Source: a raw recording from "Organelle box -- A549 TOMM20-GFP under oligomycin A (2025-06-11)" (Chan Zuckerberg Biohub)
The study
Live, uninfected A549 human lung adenocarcinoma cells, endogenously GFP-tagged at TOMM20 (mitochondrial outer membrane), were given oligomycin A (0.5 or 5 µM), which blocks mitochondrial ATP synthase, or the vehicle DMSO, 3 h or 21 h before the first frame.

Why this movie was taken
It is one vehicle-control field (DMSO, well 01) of nine in its well, for comparison with the oligomycin wells; fields may overlap and are not independent replicates. No one chose it for its content. Top left: TOMM20-GFP. Top right: brightfield, one plane. Bottom left: nuclear stain. Bottom right: merge, GFP green and nuclei magenta. There are only 3 frames, at 21, 22 and 23 h after DMSO was added, so cells can move, divide or detach unseen between them. Spinning-disk confocal, 0.349 µm per pixel. GFP is a maximum projection that may not span the whole cell depth. Fluorescence is reduced in size, with gamma 0.7 and fixed contrast; the brightest parts can saturate. Bleaching, drift and focus are uncorrected, so apparent changes in brightness or sharpness may be technical.

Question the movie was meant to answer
In vehicle-treated cells, what do the mitochondria, nuclei and cell outlines look like, and does anything change over these three hourly frames?

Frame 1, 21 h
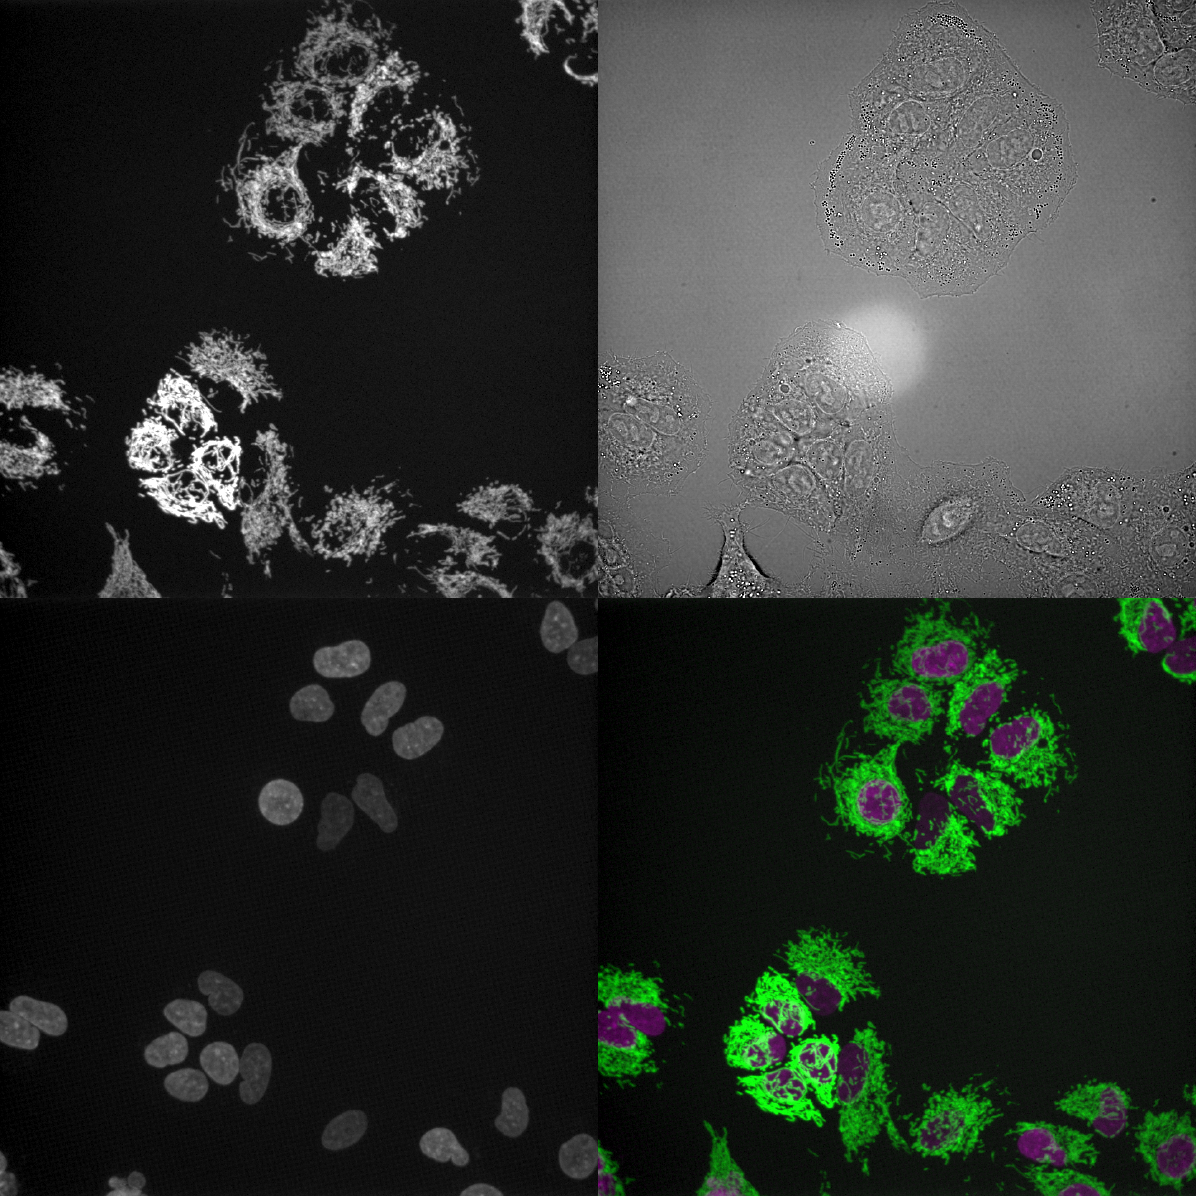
These A549 cells, a lung adenocarcinoma line that grows as epithelial islands, carry GFP on TOMM20, a receptor of the outer-membrane complex that imports nuclear-encoded proteins into mitochondria. The tag therefore maps mitochondrial shape and position, not membrane potential or ATP output. Normally, respiration pumps protons across the inner membrane and ATP synthase uses their return to make ATP. Oligomycin blocks that return, and in other cells prolonged inhibition can tip the balance from fusion toward fission. Here the cells received only DMSO, so they show the baseline.

At 21 h most cells are spread and attached, with thin margins extending well beyond their mitochondria. The mitochondria form mostly filamentous, partly branched networks, dense around the nuclei and breaking into separate short tubules toward the periphery, an arrangement that probably reflects transport along microtubules. Most nuclei are ovals, some with a shallow notch, and no mitotic figure is evident. One tapering cell at the lower edge reaches a process toward the neighbouring island, and mitochondrial filaments run into its neck. Its nucleus carries rounded satellite lobes, perhaps from an earlier faulty division; a spread cell with filamentous mitochondria gives no sign that it is dying.

Four compact neighbours in the lower island carry much brighter, thicker-looking TOMM20 tubules than the spread cells flanking them. They may be a small clone with higher tag expression, or have mitochondria packed into less area; saturation may exaggerate their thickness.

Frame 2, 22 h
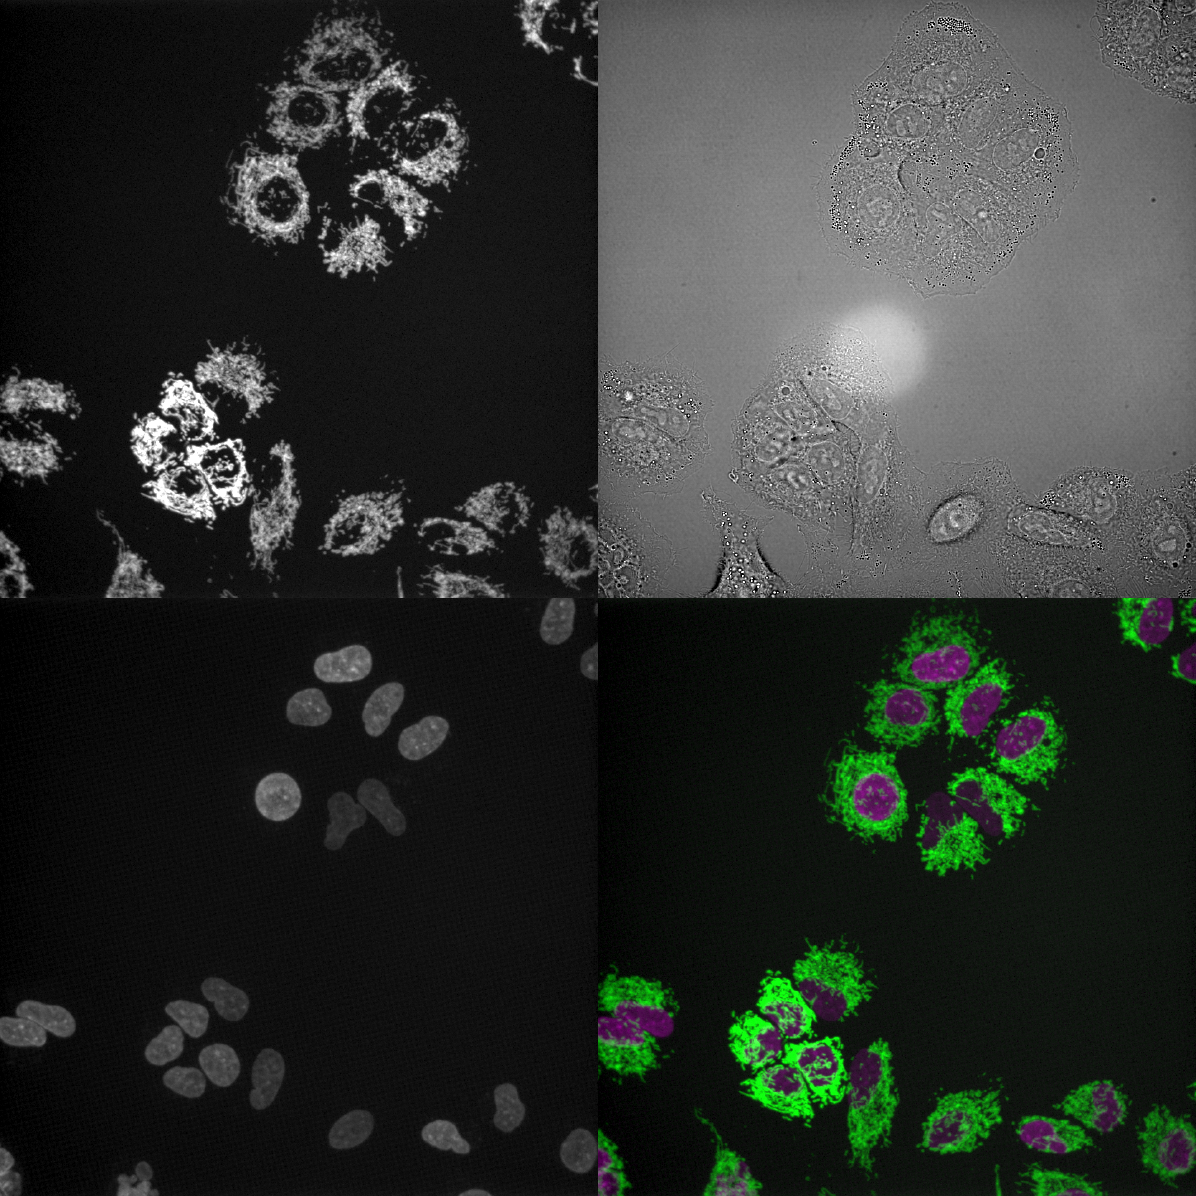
The mitochondria are being repositioned inside cells that largely hold their ground. In the upper island the thin outer margin barely moves, yet the cell with the round nucleus loses about two thirds of its outlying tubules and the strand that reached toward its neighbours, leaving a more compact perinuclear ring. Its band of refractile granules shifts several micrometres inward too, so the movement is not peculiar to mitochondria. Several other cells also show shorter, more punctate mitochondria at 22 h. Motors carrying organelles inward, some fission, or mild stress from imaging could explain this; fine detail is nearly as crisp as an hour ago, so focus explains little. Without oligomycin, it shows how much the baseline itself can vary.

The cell beside the bright group narrows into a spindle and loses its mitochondrial extension toward the next cell, and a dim nucleus in the upper island becomes more constricted, probably as its cell changes shape. The four bright cells remain distinct, with a sharper border now forming against their outer neighbours.

The process of the lower-edge cell swings away from the bright island and widens, while a long mitochondrial strand runs out into it and the nucleus keeps its satellite lobes. No mitotic figure is evident.

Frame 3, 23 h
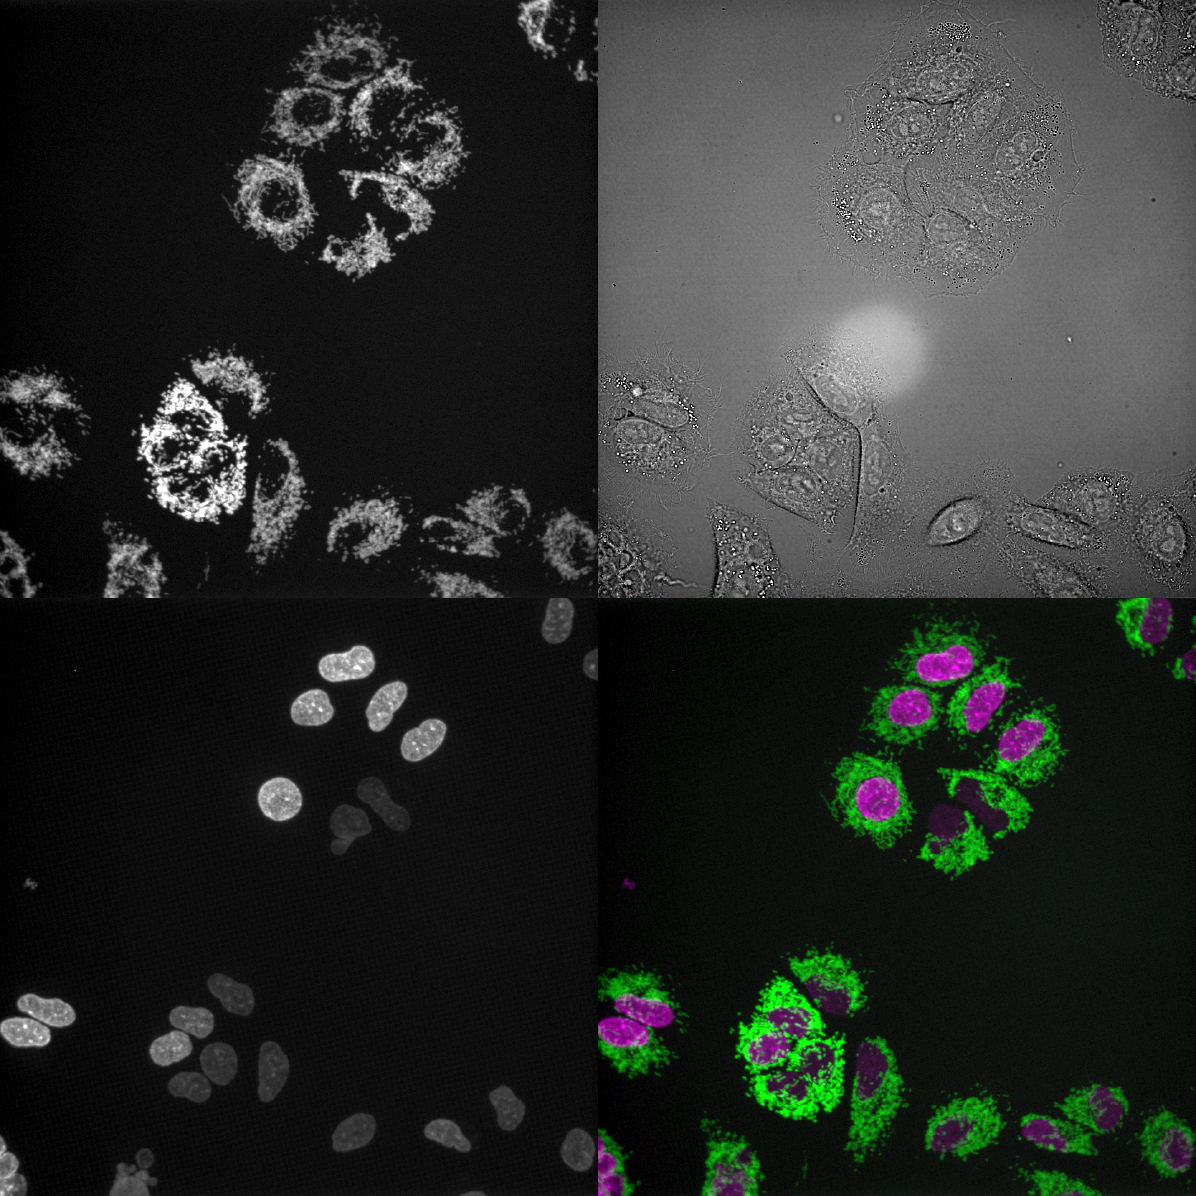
The mitochondrial networks have fragmented in many cells, and the cells themselves are contracting. In the four bright cells, the long tubules of 22 h are now short rods and dots, and the spindle cell and its neighbours show the same shift. Because the pieces are sharply separate, soft focus explains this poorly. Fission by DRP1 outpacing fusion is the likely route. The trigger is unknown without oligomycin: repeated illumination, the dye, or culture conditions could contribute, so fragmentation here cannot be credited to the drug. TOMM20 does not show whether membrane potential has fallen.

The cells stay attached, but the left pair and upper island now bristle with thin filaments where smooth margins lay, probably retraction fibres with some filopodia. Cell rounding leaves such fibres in HeLa cells (PMC10165398). Clefts sharpen inside the left pair and between the bright group and its outer neighbours, and nuclear outlines shrink by about 9%. The lower-edge cell's body and nucleus advance into its former process, which broadens.

Nuclear stain roughly doubles or more in five upper-island cells and the left pair. Within the bright group it nearly doubles in one cell and rises slightly in another, but falls by about a third or more in the other two. Opposite changes side by side probably reflect differing dye uptake or efflux rather than DNA synthesis. One dim nucleus has rounded, leaving a small lobe; no mitosis is evident.

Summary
TOMM20-GFP marks the mitochondrial outer membrane, so it shows network form, which depends on fusion, fission and transport, but not ATP production. At 21 h, these vehicle-treated A549 cells were mostly spread and attached, with branched, filamentous mitochondria dense around the nuclei and loose tubules farther out. At 22 h, several networks had become shorter or more compact; the round-nucleus cell lost most of its outlying tubules while its island's margin barely moved. By 23 h, rods and dots had replaced long tubules in many cells, most plainly in the four bright neighbours. Fission outpacing fusion is the likely route, since the pieces are sharply separate, but its trigger is unknown. Cells stayed attached but began to contract: one narrowed into a spindle by 22 h, and by 23 h smooth margins had given way to thin filaments, clefts had sharpened between neighbours and nuclear outlines had shrunk by about 9%. The lower-edge cell moved its body into a process it already had at 21 h. Nuclear stain rose in some cells and fell in two by 23 h. No mitotic figure was evident.

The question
The movie answers this partly. The 21 h frame shows the starting state: filamentous mitochondria, mostly oval nuclei and broad, thin cell margins. Change is clear between 21 and 23 h: mitochondria shorten and fragment, margins withdraw, nuclei become smaller, and nuclear stain changes unevenly. The vehicle baseline is therefore not static, so oligomycin wells need time-matched controls. Two other fields of this well also show shortened mitochondria and brighter stain in some nuclei. A vehicle field imaged from 3 h, and single fields with 0.5 or 5 µM oligomycin from 21 h, change in the same direction; several cells in that 3 h vehicle field round up. Long exposure to DMSO is therefore an unlikely cause, and something shared, such as illumination, the nuclear stain or incubation, is more likely. Blue light raises DRP1 and drives fission in R28 cells (PMC6277708), but the light dose here is unknown. Unimaged and unstained wells would be needed to decide. Hourly frames cannot resolve individual fission events, and TOMM20 does not report membrane potential.

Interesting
First, between 22 and 23 h nuclear stain at least roughly doubles in five upper-island cells and the left pair, while two dim neighbours in the upper island stay dim. In the bright group it rises in two cells and falls in two. Cells may differ in dye efflux or uptake; ABCG2 transcripts are about 2.5-fold higher in A549 cells that exclude Hoechst 33342 (PMC2234429), although the stain here is not named. The difference is clear, the cause a guess. An ABCG2 inhibitor, and counterstaining after fixation to measure DNA content, would test it.

Second, refractile granules line the upper island's margin at 21 h, then lie closer to nuclei in places, most clearly in the round-nucleus cell, where the shift has begun by 22 h. Lipid droplets or endosomes may be moving inward alongside mitochondria as the margin thins. I am fairly sure of the shift, not of their identity; lipid and lysosome dyes with faster imaging would test both.

Third, the four bright TOMM20 cells stay together throughout. They could be a clone with higher tag expression or more mitochondria. Their distinctness is certain, their kinship is not; lineage tracking and an independent mitochondrial-mass stain would help.

